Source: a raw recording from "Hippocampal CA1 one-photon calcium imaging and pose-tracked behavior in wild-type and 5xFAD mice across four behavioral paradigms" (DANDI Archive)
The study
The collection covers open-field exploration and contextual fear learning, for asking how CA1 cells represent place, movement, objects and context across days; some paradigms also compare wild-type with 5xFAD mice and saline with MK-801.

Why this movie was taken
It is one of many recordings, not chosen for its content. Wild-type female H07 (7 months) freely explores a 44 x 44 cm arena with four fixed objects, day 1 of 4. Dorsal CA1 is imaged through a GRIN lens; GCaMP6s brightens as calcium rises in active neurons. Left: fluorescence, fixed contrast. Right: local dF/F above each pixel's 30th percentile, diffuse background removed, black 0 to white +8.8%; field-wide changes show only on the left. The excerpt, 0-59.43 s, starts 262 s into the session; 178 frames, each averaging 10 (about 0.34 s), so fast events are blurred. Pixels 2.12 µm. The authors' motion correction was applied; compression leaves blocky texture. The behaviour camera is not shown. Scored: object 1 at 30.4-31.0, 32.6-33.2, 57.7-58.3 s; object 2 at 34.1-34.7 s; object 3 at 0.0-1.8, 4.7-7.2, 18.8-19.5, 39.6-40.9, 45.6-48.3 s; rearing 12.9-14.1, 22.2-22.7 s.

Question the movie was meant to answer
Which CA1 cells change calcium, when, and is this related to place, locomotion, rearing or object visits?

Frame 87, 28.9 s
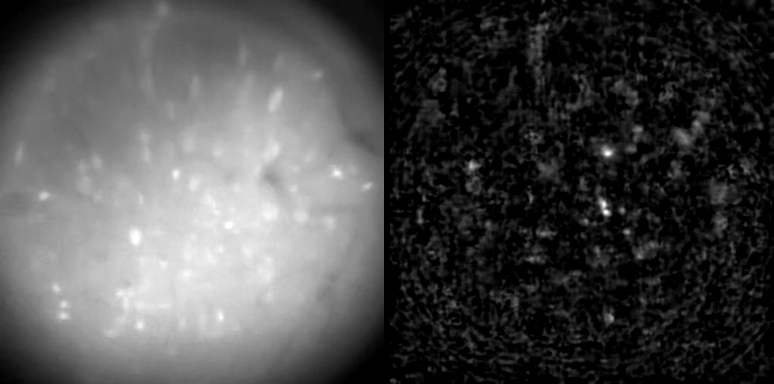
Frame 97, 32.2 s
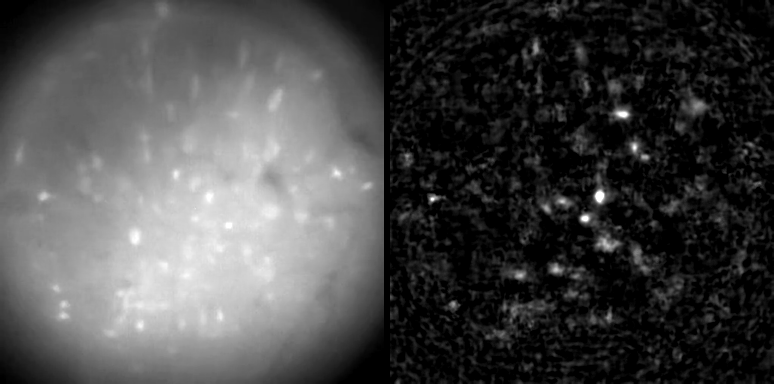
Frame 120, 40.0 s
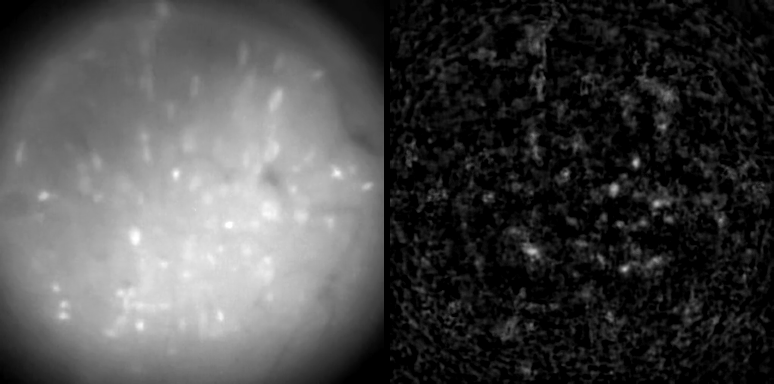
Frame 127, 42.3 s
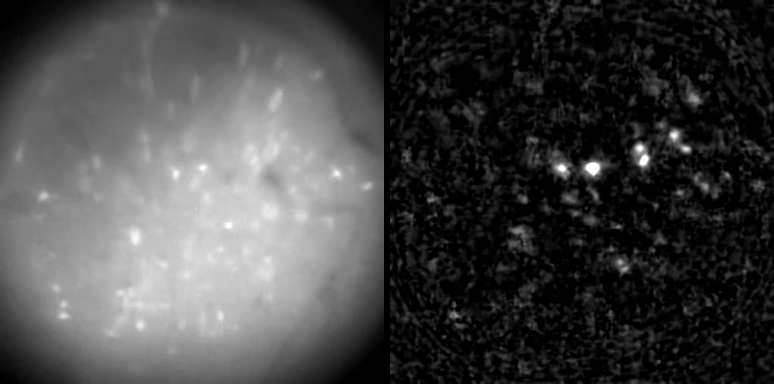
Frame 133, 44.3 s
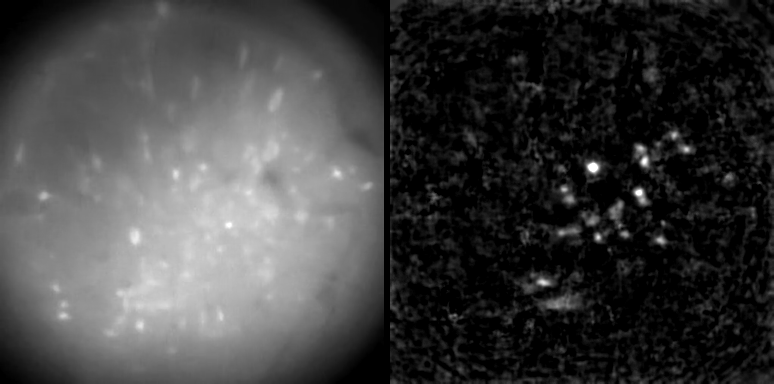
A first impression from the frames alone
A four-cell constellation reappears almost complete about 28 s later, both times just before an object 1 visit. At 28.5-28.9 s four profiles are visible together: both members of the central pair, a small cell beside the lower member, and the soma below. At 57.1-57.4 s the same four relative positions are raised again, and they are not raised together in the sampled frames between. The notes identified only two of these cells as recurring; the weaker third and fourth make chance overlap less likely. Object 1 contact follows at 30.4 and 57.7 s, and both times the mouse is speeding up by a wall. The strength ranking differs: the pair dominates first, while at 55.7 s the lower member and the soma below lead and the upper member is clear only later. Cell membership may therefore be preserved while order is not. Inference: this could be an ensemble for a route, heading or expected goal, or cells sharing one place field. The quick second object 1 visit at 32.6 s did not bring it back, which fits a route better than contact.

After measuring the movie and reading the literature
Same four hippocampal cells light up together twice
In one minute of a mouse's exploration, four neighbouring bright spots in the hippocampus, probably four cells, were lit together in only two stretches about 29 seconds apart, each before the mouse reached the same object; ordinary place-related activity is the likeliest cause, but chance is not excluded and the mouse's position was not available to test it.

What is untested comes first: position and heading are not available here, so the cause is inferred from two episodes in one mouse.

CA1 cells fire in groups set largely by where an animal is and how it moves. The first reader saw four neighbouring profiles lit at 28.5-28.9 s and again at 57.1-57.4 s, before visits to object 1.

The observation holds. All four maxima repeat within about 2 pixels, and in 178 frames they are raised together in only two stretches, 82-88 (27.2-29.2 s) and 169-173 (56.4-57.8 s); the raw panel agrees. Motion is at most 0.2 px. Unmixing from eight neighbours leaves the same two stretches. Three of four sources also fire alone at the same centroid; the lower member of the pair does not. The second episode is weaker, only 2 frames at threshold 80.

Is it luck? For these four chosen traces, shifted data almost never give two such runs (5e-5). But they were chosen by eye. Among all local foursomes, shifted data contain at least one in 2.7% of trials, using a map seeded by hand with these cells. Three fully automatic maps did not return this foursome, because the lower cell was misplaced. Chance selection therefore keeps about 0.3.

Cells farther off give some support. Without cells within 20 px, the two episodes still correlate (0.14; 0 of 2,000 shifts as high), and the second is the best match to the first. Against this, the match is at the 93rd percentile among pairs at the same lag, shifted data give that best match in 9% of cases, and a binary overlap is ordinary.

What does it mean? Both episodes begin by the wall as speed rises. Three other fast runs lack the group, so speed alone is poor. Two of two episodes precede object 1, but one of three visits has no episode, and the lead differs (3.2 and 1.3 s). Shifting the visits matches this in 3.4% of cases before allowing for four objects. Onset order is not kept. Overlapping place or route fields are likeliest, about 0.55.

Averaging ten frames and slow indicator decay blur order and lengthen overlap but cannot create four fixed positions. None of four other clips showed it; only day 2 could test these cells.

The record does not mention this and no source paper was found. Repeating CA1 ensembles are known (PMC6971911), and two-photon work finds neighbours not alike (PMC12933062). It is a real, modest instance of a familiar kind.

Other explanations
1. Chance overlap chosen by eye among many cells: about 0.3. For: two episodes only; no selection-free test found this foursome (0 of 3 automatic maps). Against: exactly two long runs at thresholds 25-70 and the wider population match.

2. Object 1 approach, goal or expectation code: about 0.07. For: 2 of 2 episodes precede contact; shifting visits gives both within 3.5 s in 3.4% of cases, 0.7% to 5.8% as the window is varied, uncorrected for four objects. The 0.7% comes from a 2 s window that the observed 3.2 s lead does not meet, so it is no evidence. Against: 1 of 3 visits (32.6 s) lacks the group (means 39, 5, 4, 13 in the window from 31.6 s); lead from joint onset differs (3.2 versus 1.3 s, about 38 versus 12 cm estimated from 2 s mean speeds).

3. Running or acceleration alone: about 0.05. Against: 3 of 3 other fast-run windows checked lack all four. True acceleration is not available.

4. Leakage, shared neuropil or motion: about 0.03. Against: unmixing, 3 of 4 solo centroids, raw panel, shifts at most 0.2 px. Residual U-Lo mixing remains, as Lo has no solo event.

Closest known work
Nearest: PMC6971911 (opened in passages). GRIN-lens CA1 imaging of freely exploring mice; repetitive synchronous population activity within a session, measured by correlation matrix and NMF ensembles. Same: CA1 groups repeat during exploration. Differs: population statistics in a protocadherin mutant, no objects, routes or neighbouring cells. What is left as new is only this compact instance and its timing relative to one object.

PMC10842170 (opened in passages): UCLA miniscope, GRIN lens, CA1; 1-s cofiring of cells carries location and environment. Same: seconds-scale cofiring in exploration. Differs: decoding over weeks, not a single local group.

PMC12933062 (opened in passages): two-photon CA1 in freely moving mice; neighbouring place and object-tuned cells are no more alike than distant ones, and bleed-through is a concern in earlier work. This warns against reading the compactness as meaningful.

PMC12517686 (opened in passages): voltage imaging, about 25 ms synchrony that links cells with different fields; far faster.

PMC8775446 (opened in passages): place-cell dynamics in free exploration; nothing on such groups in the passages read.

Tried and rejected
Against my reading:
- Automatic seeding at three settings returned this exact foursome 0 of 3 times; an earlier automatic map also misplaced Lo by 4.5 px.
- Shifting with that misplaced map gave weaker odds, about 1% for two joint epochs.
- The other local foursome that passes the same test (in H07 day 1, runs at 1, 7 and 33) was found by all three automatic maps, so this kind of recurrence is not unique to the reported group.
- Local versus participation-matched non-local sets: 2 versus 0 at >=5 frames but 3 versus 3 at >=3; no clustering claim.
- Binary overlap of distant cells at 57th percentile; same-lag percentile 93, chance best-partner 9%.
- Second episode only 2 frames at threshold 80.
- Order not preserved. Lo has no solo event. No day 2 recurrence.

Rejected: leakage from one or two cells as the whole cause, motion and saturation, speed alone.

Processing: 10-frame averaging merges events within 0.34 s, so it blurs order and could make fast sequences look joint, but not create runs of 5-8 frames. GCaMP6s decay does lengthen overlap. The 30th-percentile baseline and zero floor act on the right panel only; the left panel agrees. The excerpt is 1 minute of a 10-minute session, so 'only twice' holds for the clip alone.

